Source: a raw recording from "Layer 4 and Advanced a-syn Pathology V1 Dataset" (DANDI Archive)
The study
Alpha-synuclein preformed fibrils (PFFs), which seed Lewy-like aggregates, were injected into mouse primary visual cortex (V1), and neuronal calcium was imaged there in vivo. The collection follows layer 4 activity 3-6 months after injection (Scnn1a-Cre:GCaMP8s mice) and activity at an advanced stage (Thy1-jRGECO1a mice, 11-13 months).

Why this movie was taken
It is one of many runs, a spontaneous activity run without a described stimulus, in live Thy1-jRGECO1a mouse 1226 at 13 months. The file does not say whether this mouse received fibrils or was a control. Two-photon imaging shows jRGECO1a, a red calcium indicator in excitatory neurons that brightens when they fire; it does not label aggregates. Left: fluorescence, fixed contrast. Right: same field, dF/F above each pixel's 30th percentile in this clip, 0% (black) to +22% (white); fine speckle is noise and embossed edges are tissue motion. Raw rate 10 Hz; the clip is raw frames 1180-1779 of 3000, four averaged per frame (0.4 s apart), 0 to 59.6 s of clip time. Frames were rigidly aligned and smoothed in space and time, so brief or weak events are blunted. Scale and imaging depth not given; the picture may be rotated or mirrored.

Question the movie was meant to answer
What spontaneous activity, if any, do the labelled neurons show during this minute, where in the field, and is it separate or shared between cells?

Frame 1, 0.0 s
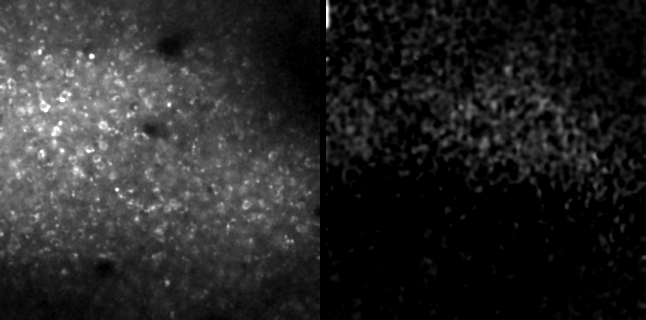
The excitatory neurons of this aged mouse's visual cortex carry jRGECO1a, whose fluorescence rises when spikes open voltage-gated calcium channels and calcium enters the cell. Many somata appear as rings because the indicator is sparse in the nucleus. The haze between them is neuropil, the mesh of dendrites and axons whose summed calcium reflects local network activity, and the dark gaps are probably blood vessels. Compact bright puncta may be processes, indicator accumulations or age-related lipofuscin, so resting brightness alone does not identify active cells.

In V1, recurrent excitation, inhibition, thalamic input and arousal normally produce sparse firing alongside shared fluctuations. Seeded alpha-synuclein can disturb synapses and excitability in other work, but this mouse's treatment is unknown, so the run asks only how its neurons behave without a described stimulus.

At the start, no soma stands out with a strong transient. Instead, the neuropil and cells across the central and neighbouring tissue on one side are weakly and diffusely above baseline, while the other side is near or below it. This could be a modest shared calcium signal, but the broad, fairly straight border could also come from tissue movement or line-by-line scanning during a rapid change; later frames must decide.

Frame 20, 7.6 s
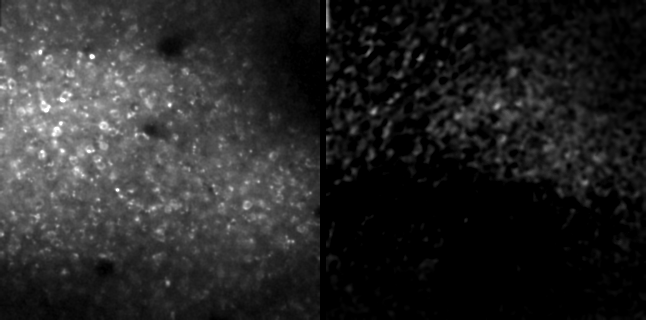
The excitatory neurons remain without a clear, lasting somatic transient. One soma-sized ring in the central tissue rises faintly at about 1.2 s, but it barely exceeds the neighbouring fluctuations and has faded by 2.4 s, so it is at most a weak candidate for a brief burst.

The central neuropil and cells stay slightly above baseline throughout, dimming from about 2 to 6 s and partly recovering by 7.6 s, while the border changes from nearly straight to oblique. This persistence argues against my earlier idea of a rapid change caught during a line scan. In other Thy1-jRGECO1a mice, V1 signals lost half their height within about 0.11 to 0.18 s of the last response peak (PMC6181368), so a calcium origin would need repeated or sustained input. A slow shift in focal depth or blood volume is probably the simpler explanation, especially as embossed cell edges appear on one side. The opposite tissue sits at or below its own baseline, which does not prove its neurons are silent.

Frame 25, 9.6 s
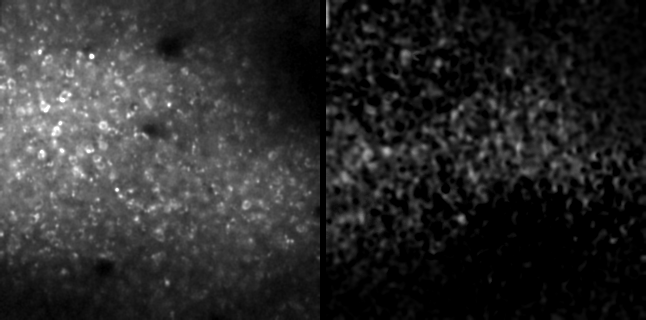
Part of the tissue that had sat below baseline now rises, but the excitatory neurons still show no convincing separate burst. From about 9.2 to 9.6 s, the low region retreats beneath the brightest group of somata, and neuropil there climbs together with several soma-sized spots, two of them over cells already visible at rest. A shared input could raise calcium in cells and neuropil together, yet the rise follows a change in embossing: nearly absent at 8.0 s, it becomes streaked at 8.4 to 8.8 s, then turns granular. That sequence points more to tissue displacement, probably including a change in focal depth, with any modest shared activity hidden beneath it.

The strongest flash, at 8.4 to 8.8 s, lies at the edge of a permanently bright punctum, so displacement explains it better than firing. A short oblique streak near the central dark gap at 9.2 s could be a dendrite or a vessel edge; it largely fades by 9.6 s. The two somata remain weak candidates.

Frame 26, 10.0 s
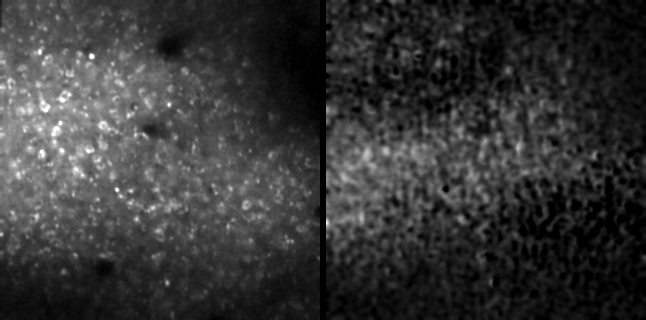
The excitatory network now shows a broad, shared rise that is strongest in the neuropil around and below the brightest somata. Within 0.4 s it spreads farther into the low region, and even the tissue that was darkest comes up to or just above baseline; most of the field is now raised, by about 4% in the typical place. The two candidate somata stay raised but barely climb further while the neuropil around them catches up, so they look less like separately firing cells and more like part of a regional change.

A synchronous volley of input could raise calcium this fast across many dendrites and axons, and the smoothness of the rise fits that better than sideways displacement alone. Movement still contributes: cell edges are embossed in the tissue above and in the low region on the opposite side, and one permanently bright punctum stays below baseline while its surroundings rise, as a shift or focus change could produce. Shared activity is therefore more plausible than at 9.6 s, but unproven; a decay over the next second or two without renewed embossing would support it.

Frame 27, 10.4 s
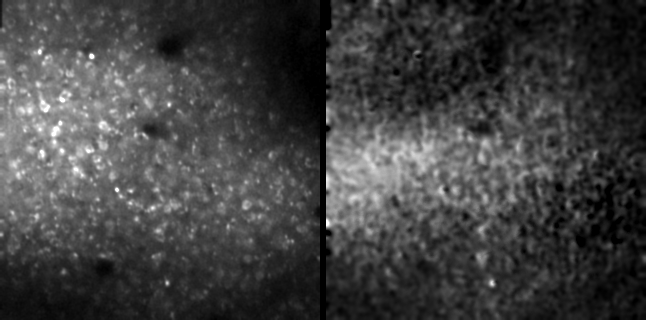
The excitatory network's shared rise is still building, and it is strongest in the neuropil beneath the brightest somata. The signal now fills the space between cell bodies so evenly that the two candidate somata no longer stand out, which weakens the case for their firing separately. Synchronous input to many dendrites and axons could produce this, with jRGECO1a summing repeated calcium entry over several hundred milliseconds.

The rise is field-wide rather than an exchange between areas: the tissue just above brightens too, only much less (about 4% against 13% in the band), and the typical place gains nearly 7%. A sideways shift cannot add light everywhere at once, though a change in focal depth might. Movement is present, because permanently bright puncta again show paired light and dark edges, so the flash at the isolated punctum far from the band is probably displacement. A soma-sized patch near it also brightens, but it had an embossed edge at 10.0 s and is only a weak candidate. The central dark gap, probably a vessel, rises less than the tissue around it, as expected if the signal comes from labelled tissue.

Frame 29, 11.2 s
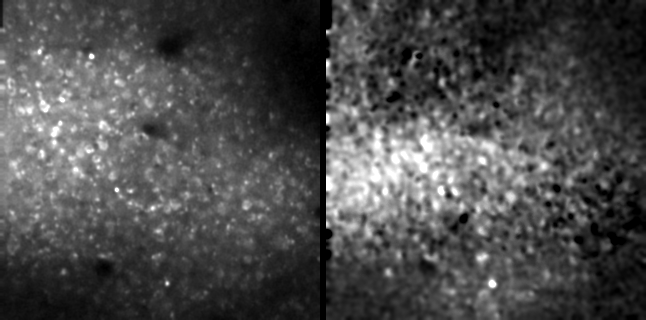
Nearly the whole excitatory network is raised at once while the cortex shifts through the focal plane, so activity and movement are mixed here. The rise spreads through 10.8 s and holds at 11.2 s: almost all of the field is above baseline, by about 9% typically, 16% in the band and in the dim tissue on the far side of it, and 11% in the tissue beyond the central vessel-like gap. Common input or a change in arousal could lift neuropil calcium this widely.

The brain has also moved. Resting rings fill in or blur, many soma-sized bright spots appear among a few sharply dimmed ones, and a dark spot just outside the band persists in both frames, as when some cells leave focus and others enter. In awake mice, axial shifts of several microns do occur and change the brightness of small structures (PMC7318612). Individual spots, including the isolated punctum and the soma-sized patch near it, are therefore unsafe as evidence of firing. A focus change might also contribute to the broad gain, but the field-wide rise is not explained by cells merely trading places.

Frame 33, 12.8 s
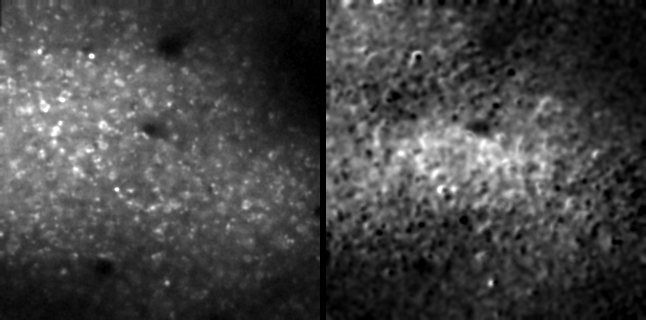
The shared rise begins to fall just after the cortex's strongest movement. The band of neuropil and somata holds near 16% through 12.4 s, when the cell pattern is most blurred, then drops to about 11% by 12.8 s, most on the side where it had been strongest. A plateau of about two seconds would need continuing input, because jRGECO1a clears quickly; for the same reason, a fall this fast is compatible with input stopping.

Movement and activity are still hard to separate. Between 12.4 and 12.8 s the cells regain much of their resting appearance and the isolated punctum fades to a paired light and dark edge, as expected when displaced tissue returns. The soma-sized spots of 11.2 s blur by 12.0 s and many reappear in place at 12.4 s, so they are probably displaced cells rather than neurons firing twice. However, the return does not take the whole signal with it. Nearly all of the field remains raised, by about 7% typically, and neuropil beside the central vessel-like gap is still near its highest, which makes residual shared calcium likely.

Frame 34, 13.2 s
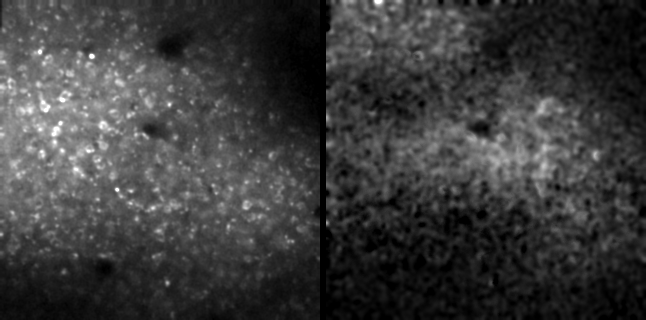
The cortex is back in place, yet the excitatory network is still raised, which is the best evidence so far that calcium took part in this swing. The isolated punctum and the paired spots lose almost all their contrast, embossed edges largely disappear and resting rings regain their normal look, so focus has essentially recovered. Despite this, nearly all of the field remains above baseline, by about 5% typically, down from 7% at 12.8 s.

The signal fades unevenly. The band beneath the brightest cells falls to about half of its 12.8 s level and the tissue below it drops sharply, though it remains slightly above its own baseline. The neuropil beyond the central vessel-like gap has hardly fallen at all, at about 11%, and one soma-sized patch there persists from 12.8 s. A smooth loss across tissue whose cells look unchanged suits waning neuropil input better than further displacement. A slow blood-volume change could look similar, and no neuron shows a clear separate transient.

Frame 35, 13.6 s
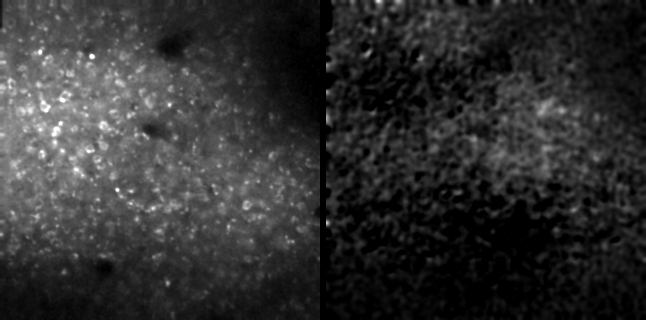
The excitatory network continues to quieten, with the tissue holding nearly still. Within 0.4 s the typical rise falls from about 5% to under 3%, and the neuropil around the brightest somata and below the central vessel-like gap returns close to baseline. Soma-sized dark spots and paired edges appear at bright puncta, but they reflect only a very small sideways shift: the cells keep their resting appearance. Calcium clearing as input wanes is therefore the better explanation of this smooth loss, although a slow change in blood volume cannot be excluded.

The rise on the far side of the gap, away from the brightest somata, outlasts the loss elsewhere at about 8%. That regional difference suggests its neuropil kept receiving input for longer. One soma-sized patch there has stayed raised since 12.8 s, making it a better candidate for residual calcium than the earlier flashes. It has no clear onset or decay, however, and it sits inside raised neuropil, so separate firing remains unproven.

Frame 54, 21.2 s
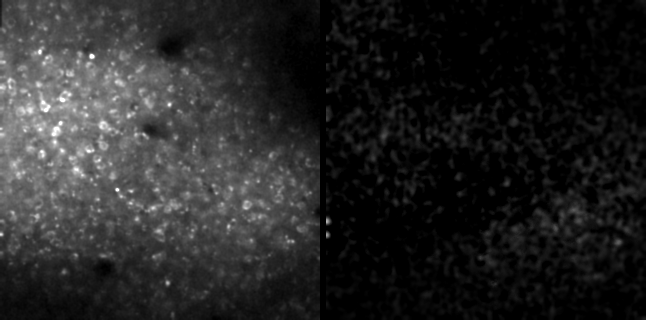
The excitatory network grows quieter overall, with no clear separate burst in any neuron. The neuropil rise beyond the central vessel-like gap falls from about 8% to under 4% by 14.8 s and is mostly at baseline by 20.0 s. The soma-sized patch I favoured at 13.6 s loses its distinct contrast by 14.8 s; that timing could suit waning activity, but it fades along with its surroundings, so separate firing remains unproven.

A small regional rise interrupts the quiet. Neuropil below the brightest somata reaches about 4% at 16.8 s and is back near baseline by 17.6 s, while the tissue farther from them peaks about 0.4 s later and fades by 18.8 s. Input spreading from one area to the next could do this. However, the cortex makes its largest sideways shift of this interval at the same time, with cell edges stretched first one way and then another, so the cause stays open.

By 21.2 s the far tissue is faintly raised again, smoothly and with little embossing. Weak shared neuropil calcium or a small focus shift could explain it.

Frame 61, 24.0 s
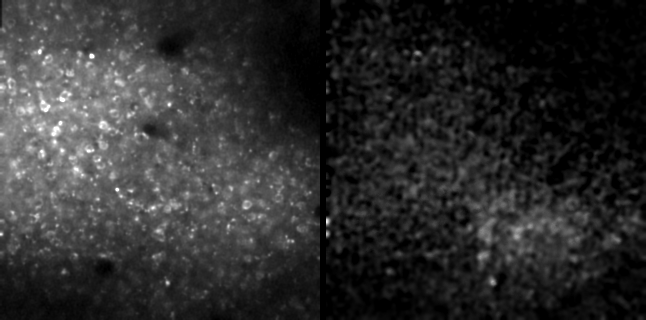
The excitatory network shows another regional rise, this time with the strongest case so far for shared calcium. The neuropil first sinks through 21.6 to 22.0 s amid streaked cell edges, so the faint rise I noted at 21.2 s was brief. From 22.4 to 23.2 s, neuropil below and around the brightest somata climbs smoothly with little embossing, as common synaptic input to many dendrites and axons could produce.

The peak then moves into the tissue beyond the brightest somata, where a compact patch with several soma-sized spots strengthens by 23.6 s and reaches about 7% at 24.0 s as the first area eases. The cells there keep their places and outlines while they brighten, which is how active cells embedded in active neuropil would look. The isolated punctum brightens too, and being a fixed bright structure it may belong to an active cell or simply stand out from its haze. The patch has one rather abrupt side, and a slight focal tilt is not excluded. Because the somata rise with their surroundings, the signal is shared and none is shown to fire separately.

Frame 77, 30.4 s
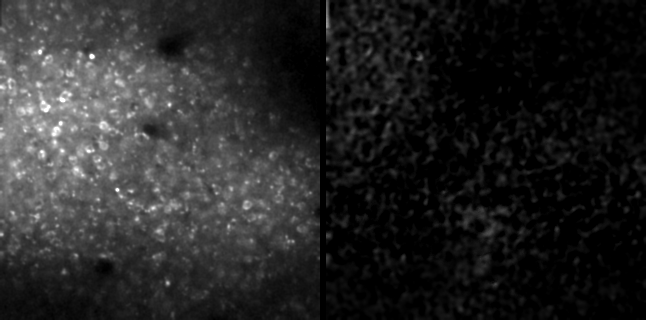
The excitatory neurons beyond the brightest somata show the strongest rise yet in that tissue, and it behaves as one unit rather than as separately firing cells. The patch climbs to about 13% near 25.6 s and is still near 11% at 27.2 s, with several soma-sized spots holding their places inside brightened neuropil. Haze and cells brighten together and the cell pattern stays the same, so shared calcium from sustained common input is more plausible than tissue leaving or entering focus.

The activity then shifts. Neuropil below the brightest somata rises again to a peak of about 7% at 28.0 s, while the patch falls to about half of its peak by 28.4 s and keeps fading. Tissue beneath the upper vessel-like gap sinks about 3% below baseline at the same time, so different areas are taking separate courses. Streaked edges show a small sideways shift during this change, too small to move regional brightness much.

At 30.4 s most neuropil is back near or below baseline. The weak rise around the brightest somata ends at an abrupt, nearly straight border whose cause is unclear.

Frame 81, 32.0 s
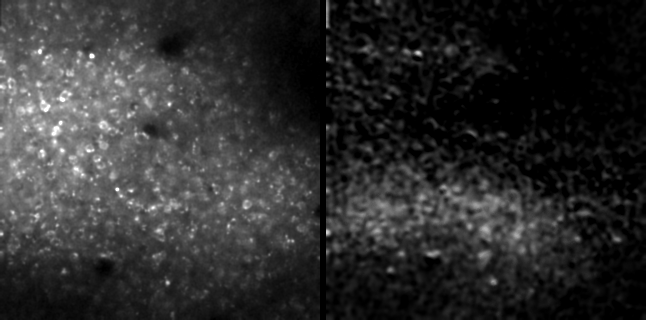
The excitatory network shows another regional rise, in much the same band of neuropil below the brightest somata that rose near 28 s. The signal is faint at 30.8 s, spreads across the band by 31.2 s, climbs fastest to 31.6 s and reaches about 7% at 32.0 s, still growing in the tissue farther from the brightest somata. Common input reaching many dendrites and axons could build jRGECO1a signal this smoothly over about a second, and several soma-sized spots in the band rise along with the neuropil rather than on their own.

The cortex also shifts slightly. The diffuse rise around the brightest somata breaks into streaks, bright edges appear beside the central vessel-like gap, and one spot near the lower gap has a dark side beneath it, so it is probably a displaced structure. These edge effects are local, whereas the band brightens with its cells in place. Recurrence in one fixed territory therefore favours repeated shared input, with a small focal tilt as the remaining rival. No neuron fires clearly alone.

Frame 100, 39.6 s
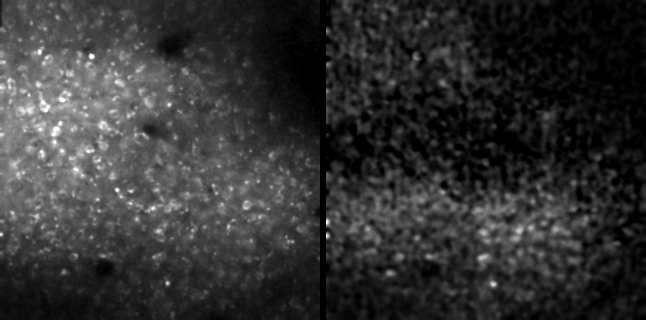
One excitatory neuron is probably active apart from the network, the best candidate so far. A compact patch, soma-sized or slightly larger, appears at 32.8 s in quiet tissue beyond the central vessel-like gap and stands out by 33.2 s. It stays about 12 to 16% above baseline in place through 36.0 s, is faint at 37.2 s and indistinct by 38.4 s. It has no dark partner edge, keeps its level when the regional signal dips near 34.4 s, and outlasts it slightly. jRGECO1a would need repeated spiking to stay up this long; a dim cell drifting into focus is less likely but not excluded.

The larger rise moves by 33.2 s from the band to the neuropil farther from the brightest somata, where two bright spots hold position until 36.0 s. A second wave peaks there near 35.6 s, about 12%, and the signal collapses by 37.2 s, with streaked edges following at 38.4 s. By 39.6 s the band, the same two spots and the isolated punctum are raised again. Cells and haze brighten together without changing their pattern, so shared calcium recurring in the same territory is the better reading.

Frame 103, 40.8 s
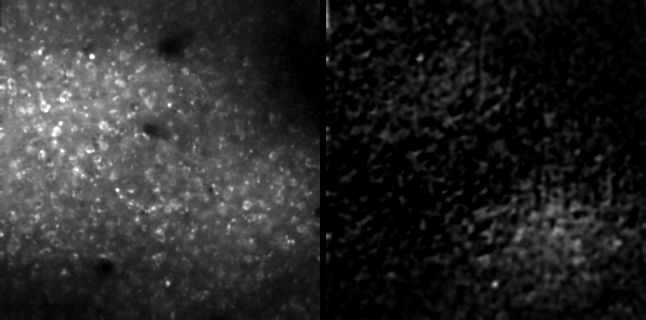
The excitatory network's regional rise again moves from the band below the brightest somata into the neuropil farther from them, then fades. The band loses its signal from 39.6 to 40.4 s, while the far patch peaks near 11% at 40.0 s, is centred slightly farther out at 40.4 s and has fallen by more than half by 40.8 s. The same order, band then patch, appeared near 22 to 24 s and 31 to 33 s, with a delay of roughly half a second to a second. Population activity propagates as waves in cortex in other work (PMC8632658), and the patch's quick fading is compatible with jRGECO1a clearance.

The somatic spots in the patch brighten and dim with their neuropil while keeping their places and outlines, as expected of cells sharing input. Streaked cell edges at 40.8 s show a small shift but do not explain the passage of brightness. A tilting focal plane is not excluded, though it should change which structures are in focus, and it does not visibly do so. The isolated punctum stays bright as the patch fades, so the two are not strictly locked. No neuron shows a separate burst.

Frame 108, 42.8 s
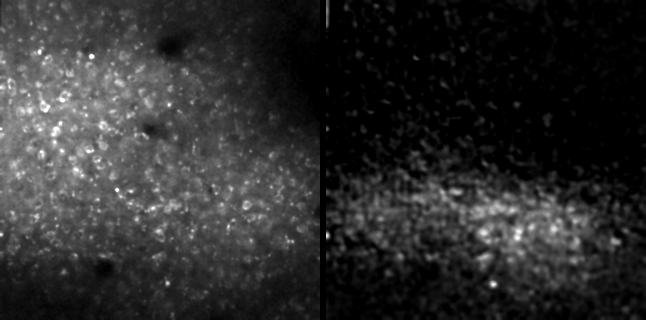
The excitatory network enters another regional rise, only about two seconds after the last one peaked, and it again ends up strongest in the neuropil beyond the brightest somata. That patch is weakest near 41.2 s. By 41.6 s it and the band below the brightest somata are both faintly raised. The band leads at 42.0 s and peaks at 42.4 s as the two join, and the patch peaks at 42.8 s, near 10%, as the band's near end eases. Both areas begin rising together, so the wave is not a clean front, but the later peak in the far patch repeats the order seen at 40 s.

Shared input could build jRGECO1a signal over about a second like this, and the rise is smooth. Tissue around the brightest somata and central vessel-like gap sinks 1 to 2% below baseline in step; suppressed or withdrawn input there, or a slight focal tilt, could do that. The familiar two spots and isolated punctum brighten in place again with their haze, which fits cells or processes sharing the activity and shows no neuron firing separately.

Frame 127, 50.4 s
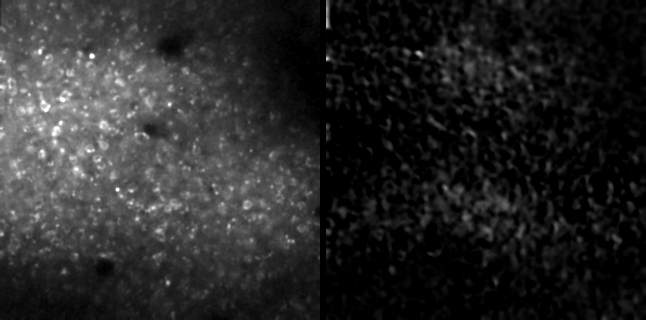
The excitatory network stays regionally raised for about six seconds and then falls to near baseline, without any neuron clearly firing alone. At 44.0 s the patch beyond the brightest somata has halved, and its two familiar spots and the isolated punctum dim with it, yet the neuropil of the band remains smoothly raised. The two areas can therefore be active separately, as neighbouring patches of dendrites and axons with partly different input would be.

The band then climbs to about 9% by 44.8 s, rising to 11% toward the far patch at 45.2 s, and the signal concentrates into that patch by 47.6 to 48.0 s, near 12%. The same spots brighten in place each time. Repetition alone could mean structures re-entering focus, but the cell pattern stays unchanged between peaks and troughs, so cells repeatedly recruited with their neuropil are more likely.

The patch falls to half by 49.2 s amid streaked cell edges, and tissue beneath the upper vessel-like gap rises by about 3% as it falls. Activity could be handed between areas, or the cortex could be tilting slightly. At 50.4 s only weak, diffuse rises remain there and below the central gap.

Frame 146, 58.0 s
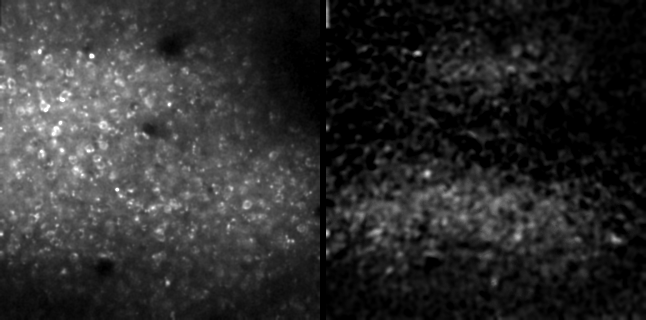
One excitatory neuron probably fires apart from the network here, the clearest such event in the clip so far. A compact, soma-sized spot below the brightest somata is absent at 52.8 s, appears by 54.0 s, is visible at about 20% at 54.4 s, climbs to a peak of about 43% at 56.0 s, remains near 29% at 56.8 s and is down to half its peak by 58.0 s. jRGECO1a would need a burst or repeated spikes to stay up this long, and the later fading suits firing that tapers off.

The surrounding neuropil does not share this time course. The band is raised at 51.6 s without the spot, collapses at 56.8 s while the spot stays bright, and returns at 58.0 s as the spot fades. The spot also holds its place without a dark partner edge, unlike the displaced puncta. Movement of the plane is therefore a poor explanation, and this candidate replaces the one at 33 to 37 s as the strongest.

The band meanwhile rises and falls every three seconds or so, with the tissue farther out peaking about 0.4 s after it, while cells keep their pattern. Shared calcium is the likelier cause, with focal tilt not excluded.

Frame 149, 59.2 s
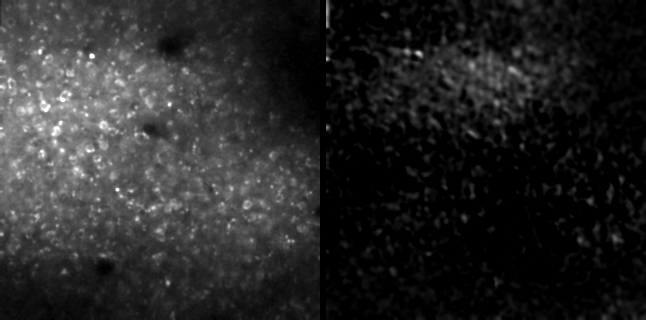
The candidate neuron's signal finishes falling here. Its spot, already weaker at 58.0 s, fades to about 14% by 58.4 s and is indistinct by 58.8 to 59.2 s, with no renewed rise. In other Thy1-jRGECO1a mice the indicator lost half its signal within about 0.2 s (PMC6181368), so a fall spread over two to three seconds means that spiking probably tapered rather than stopped at once. It remains the clearest separate event. Its last step coincides with the surrounding band's loss, so the fading haze may add to it.

The band's neuropil eases by 58.4 s, drops steeply by 58.8 s and lies below baseline by 59.2 s, while neuropil beneath the upper vessel-like gap rises to about 5% and spreads toward the brightest somata. Activity could shift between neighbouring networks, as it may have near 49.2 s; a tilting cortex could also dim one area and brighten another, but the cells show no matching loss of focus. The oblique streak beside the central gap persists throughout, probably a vessel or process edge slightly displaced. No new neuron stands out.

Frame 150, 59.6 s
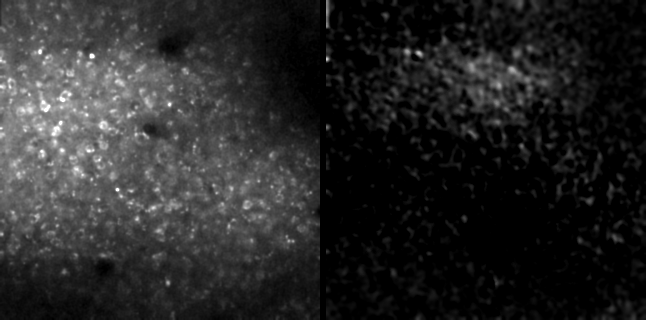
The excitatory neurons end the minute without a new separate burst. The regional rise is now in the neuropil just beneath the upper vessel-like gap, where it edges up to between 5 and 6%, its highest in the last half of the clip, and becomes more concentrated and granular. The band below the central gap stays under its baseline, and the candidate neuron's spot does not return. Several small spots in the raised patch brighten slightly with their surroundings, as cells and neuropil sharing input would do.

A small displacement is present as well: the oblique streak beside the central gap now has a dark partner beneath it, as a shifted vessel or process edge would, and a permanently bright punctum keeps its paired light and dark edge. Such edges are local and cannot by themselves lift a whole region.

Over the clip, the neuron active near 54 to 58 s remains the best evidence for separate firing. Shared neuropil calcium is the likelier source of the regional swings, clearest after 22 s, though small axial shifts or blood-volume changes are not excluded. Nothing here indicates whether alpha-synuclein pathology is present.

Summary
Excitatory neurons in this aged visual cortex carry jRGECO1a, which brightens as spikes admit calcium; neuropil sums calcium from many dendrites and axons. Most somata showed no strong separate transient. Instead, the tissue rose and fell in regions. The largest swing ran from about 10.0 to 13.6 s and lifted nearly the whole field, by about 9% typically and 16% in the band below the brightest somata. The brain moved through focus during it: rings filled or blurred from about 10.8 to 12.4 s. By 13.2 s the cells looked normal again, yet most of the field was still raised and then faded, so movement does not explain all of it.

Weaker swings of about 5 to 13% followed near 22-30, 31-37, 39-41, 42-49 and 51-59 s, mostly in that band and in a patch farther out, which usually peaked 0.4 to 0.8 s later. Cells kept their pattern while they and the haze brightened together. The last rise lay beneath the upper vessel-like gap. One neuron behaved differently: it rose from 54.0 s, peaked at about 43% at 56.0 s and faded by 58.8 s while its surroundings stayed near baseline.

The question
Separate activity is sparse: one probable neuron below the brightest somata at 54-58.4 s, and a second, weaker one beyond the central gap at 32.8-37.2 s. The same search found far more somatic events in a spontaneous run from another mouse in this collection, so it can detect them, but smoothing and movement could still hide brief firing here. Shared activity dominates and is probably real after 22 s, because regional brightness changed without matching loss of focus and sideways shifts were too small to cause it. The 10-13 s swing mixes activity with movement. Small axial tilts, illumination and blood-volume changes are not excluded. Nothing here reveals treatment or pathology.

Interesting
First, regional swings recurred every few seconds, usually in the order band then far patch. They could be activity spreading between neighbouring territories, since neuropil signals in V1 are coherent over at least 200 µm in other work (PMC5519560). I am confident of the recurrence and order, less so of the cause; the same field also shows regional lobes in a grating run, with somewhat different outlines. A calcium-insensitive second label with body and pupil tracking would separate activity, movement and arousal.

Second, the 54-58 s event lasted several seconds, whereas this indicator lost half its signal within about 0.2 s in other Thy1-jRGECO1a mice (PMC6181368). It probably means sustained firing, perhaps from altered excitability, but one cell cannot show that. Neuropil-corrected traces at 10 Hz across all 3000 frames, then targeted electrical recording, would test it.

Third, several compact puncta stayed bright throughout. jRGECO1a accumulates in lysosomes in these lines (PMC6181368), so they could be that, lipofuscin or bright processes; one far from the band rose with the regional signal and may belong to an active cell. Spectral or lifetime imaging, followed by histology for lipofuscin, lysosomes and phosphorylated alpha-synuclein, could distinguish these.

